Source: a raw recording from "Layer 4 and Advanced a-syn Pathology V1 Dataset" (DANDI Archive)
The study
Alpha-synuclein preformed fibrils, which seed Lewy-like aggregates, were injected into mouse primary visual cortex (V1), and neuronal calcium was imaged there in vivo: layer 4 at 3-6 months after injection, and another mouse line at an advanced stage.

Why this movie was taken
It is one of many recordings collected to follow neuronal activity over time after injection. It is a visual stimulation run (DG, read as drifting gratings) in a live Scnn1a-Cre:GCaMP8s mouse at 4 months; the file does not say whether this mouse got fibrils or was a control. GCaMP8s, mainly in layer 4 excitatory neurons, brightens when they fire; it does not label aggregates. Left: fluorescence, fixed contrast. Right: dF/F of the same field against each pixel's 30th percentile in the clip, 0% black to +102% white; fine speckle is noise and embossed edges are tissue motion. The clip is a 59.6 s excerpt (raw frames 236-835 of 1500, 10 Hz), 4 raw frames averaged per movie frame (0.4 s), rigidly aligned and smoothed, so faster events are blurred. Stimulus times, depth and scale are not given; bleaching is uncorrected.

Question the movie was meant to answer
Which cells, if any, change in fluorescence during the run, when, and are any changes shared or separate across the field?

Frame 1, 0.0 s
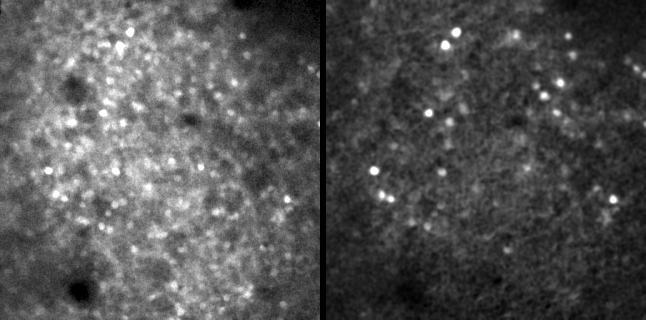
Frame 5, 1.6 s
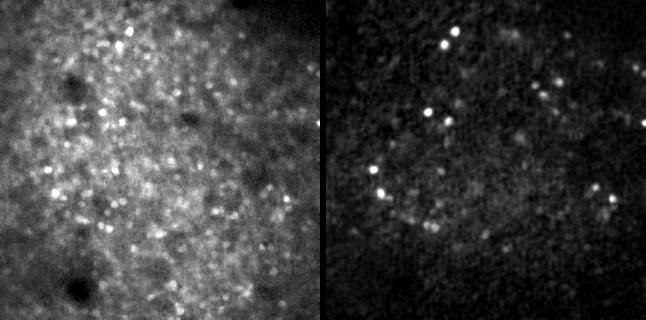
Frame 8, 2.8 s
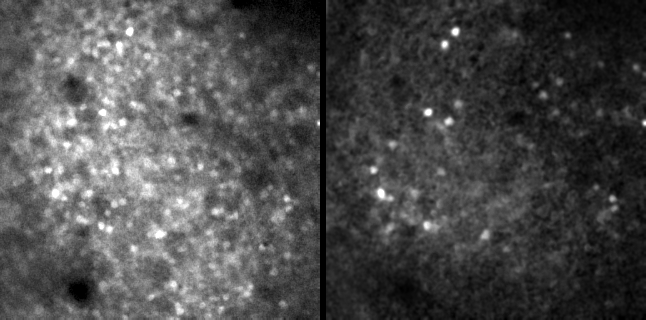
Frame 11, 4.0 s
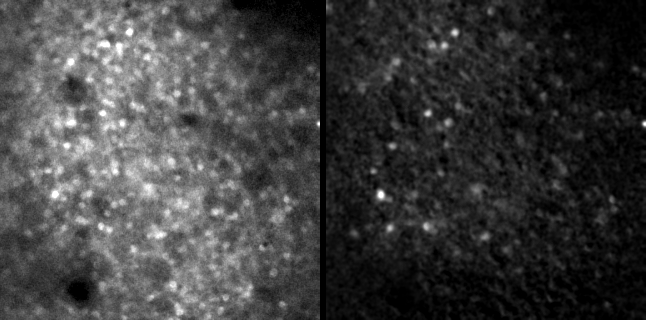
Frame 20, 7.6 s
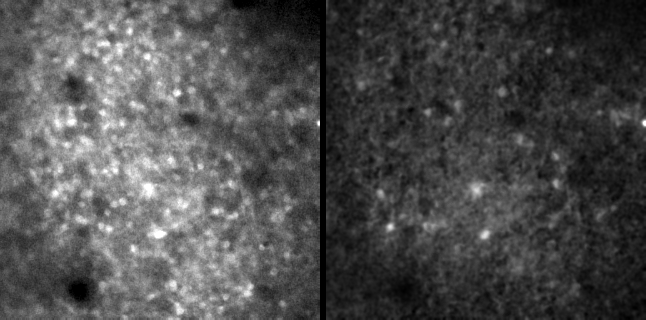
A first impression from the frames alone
Neurons seem to be recruited in the same order twice, about 32-36 s apart, and the repeat stops before the deepest lull. Earlier notes reported that the 0.0 s group returns at 34-38 s. The sheets suggest the order returns as well. First pass: the upper far-left soma leads at 0.0 s, the soma just below it takes over by 1.6-4.0 s, the cell right of and above them flares at 3.2 s, the lower-middle soma is strong at 7.6-11.6 s, and the right soma and the soma beside the upper-left vessel-like patch are strong at 11.6-14.8 s. Second pass: the upper far-left soma is bright at 35.2 s, the one below it by 37.2-38.8 s, the 3.2 s cell reappears at 38.8 s, and the lower-middle and right somata are bright at 42.4 s. The soma beside the vessel-like patch is bright at 42.4-44.0 s. The far-right pair also hands over from upper to lower cell in both passes. The match is incomplete: the broad central focus does not return, the second pass looks shorter toward its end, and the cells bright at 15-24 s are not the ones bright at 50-59 s. A repeated grating order is the simplest explanation, with the failure after 44 s then reflecting a state change. A spontaneous sequence is also possible. Focus drifting away and back would more naturally reverse the order than repeat it. The sequence was picked out after viewing, so chance selection is a real risk.

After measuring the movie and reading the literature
Repeated firing order in visual cortex: chance-level
Many of the same nerve cells in a mouse's visual cortex light up twice about half a minute apart, mostly early cells before late ones, but two-thirds of the late cells do not return and the match in order is no better than slow, shared activity gives by chance.

The movie shows layer 4 neurons in mouse V1 during a grating run. The first reader proposed that neurons are recruited in the same order twice, 32-36 s apart. The test this claim needs, whether the order is more alike than slow correlated activity would give, came out against it. Surrogates that keep every cell's spectrum and the shared correlations reach the observed match in 11% of draws at the chosen windows and 44% when the second pass may fall anywhere. The same test readily detects an implanted repeat.

What is seen is a partial return. Of 65 early cells, 45 come back and 30 of those peak in the first half of the second pass. Of 45 late cells only 15 come back, 12 of them in the second half. The ten hand-picked cells agree better (rho 0.81, delay 32.7 +/- 3.3 s), but they were chosen for it, and the agreement reduces to an early group before a late one. After the lull, 14 of 65 early cells are active again at 49-54 s with 1 of 45 late cells, so the pattern does not simply stop.

Drift is an unlikely cause: soma shapes and positions hold, though the cells checked were selected for stability. Averaging to 0.4 s could blur fine order but not create flares lasting ten seconds. The excerpt starts mid-pass and shows two passes at most.

Is it the gratings? A 4-s rhythm is present in the grating runs and missing from the spontaneous one. Two of five grating runs repeat evoked patterns after eight trials; pooled, this is p=0.11 after lag correction, and the main movie shows none (p=0.22). Its plateaus span several gratings and resemble the same mouse's spontaneous activity (75% and 76% slow variance). A grating contribution remains possible, since the stimulus log is missing. Some results lean the reader's way: this movie has the highest order statistic of six, and lag 34 s ranks second after removing the 4-s cycle.

The best account is slow ensemble-like activity with partial recurrence, its two-step order noticed after viewing. Why cells return is untested; running or arousal may contribute. The nearest paper I opened, PMC10781645, found slow periodic cells but no such sequences in visual cortex; PMC8376248 reports recurring V1 ensembles. Nothing here bears on synuclein pathology, because this mouse's treatment is unknown. The decisive test is the full 150 s recording with stimulus and running logs.

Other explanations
1. Repeated grating order (first reader's preference; about 18%). Decisive test, the logged order, cannot be run. Substitute test in the main movie came out against: no eight-trial evoked repeat (p=0.22; 0.96 corrected for ten lags), although an implanted repeat of weight 0.2 is detected (p<0.001; a check, implant uses the full pattern, so it is an easy case). Only 2% of variance is at 4 s, named delays span 27-38 s, plateaus last several trials. FOR: a 0.25 Hz cadence, with across-cell phase locking best of 36 frequencies in 3 of 5 grating runs (rank 3 and 9 in the others, 34 in the spontaneous run), and phase from file start within about 1.3 s in all five. Eight-trial repeats in 2 of 5 grating runs (other6 p=0.006, other5 p=0.005; lag-corrected 0.048 and 0.067); pooled over five, eight is the highest lag, p=0.011 uncorrected and 0.11 corrected. A 32-s, eight-direction cycle is therefore a hint only. Slow activity riding on tuned responses would escape the evoked test.
2. Real internally generated sequence (about 6%). FOR: named order, compression, faint forward band. AGAINST: order test not beyond chance; late group mostly absent; 0 of 5 elsewhere.
3. Focus or tissue drift (about 3%): stable shapes and small shifts argue against, with the selection caveat; axial position was not measured.
4. Arousal or running gating the field (compatible with the best explanation): shared dip at 46-47 s and abrupt blocks. No behaviour record.
5. Fibril pathology: treatment unknown, not testable.
6. Processing: the clip's 0.4 s averaging and smoothing could blur fast order within groups or tie peaks, but not create flares 10 s long or a 33-s return. The excerpt (600 of 1500 raw frames) cuts off pass 1's start and any further passes, so it could make two chance returns look like a cycle. Per-pixel dF/F was not used for the traces. The movie is one plane with no projection.

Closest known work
Nearest: PMC10781645 (opened, passages read), minute-scale oscillatory sequences in medial entorhinal cortex. Same: slow ordered recruitment over tens of seconds. Differs: in 19 visual cortex sessions they found ultraslow periodic cells but no oscillatory sequences, and suggest running speed as the cause of the slow changes.
PMC8376248 (opened, passages read): layer 2/3 V1 ensembles recur in spontaneous and grating-evoked activity over weeks; seqNMF sequences (about 1 s windows) persist. Same: recurring V1 groups. Differs: layer, far shorter sequences, longer recordings.
PMC8643497 (not opened; opening of abstract only): cortical dysfunction after striatal synuclein seeding; different seeding site and age.
Left as new: only that a partial return of slowly active cells is seen in layer 4 in one 60 s clip. No ordered repeat is established.

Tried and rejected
ROI similarity maps: no clear off-diagonal stripe at 32-36 s, only a slight bump near 32 s. High-passed lag profiles lie largely in circular-shift bands, a weak null because each cell keeps its own autocorrelation. Windowed forward-order score: claimed placement at the 97th percentile within the movie (0.165), below the best elsewhere in it (0.25) and in other movies (up to 0.35). Principal-component-shift surrogates gave inflated correlations and were discarded. The random-ten-cells test used too loose an activity threshold and is not relied on. The earlier suggestion of an eight-trial stimulus cycle weakened to p=0.11 after lag correction. A check failed for a software reason. Registering this mouse's other runs to this field failed. Not possible here: all 1500 raw frames, stimulus log, running or pupil record, treatment.

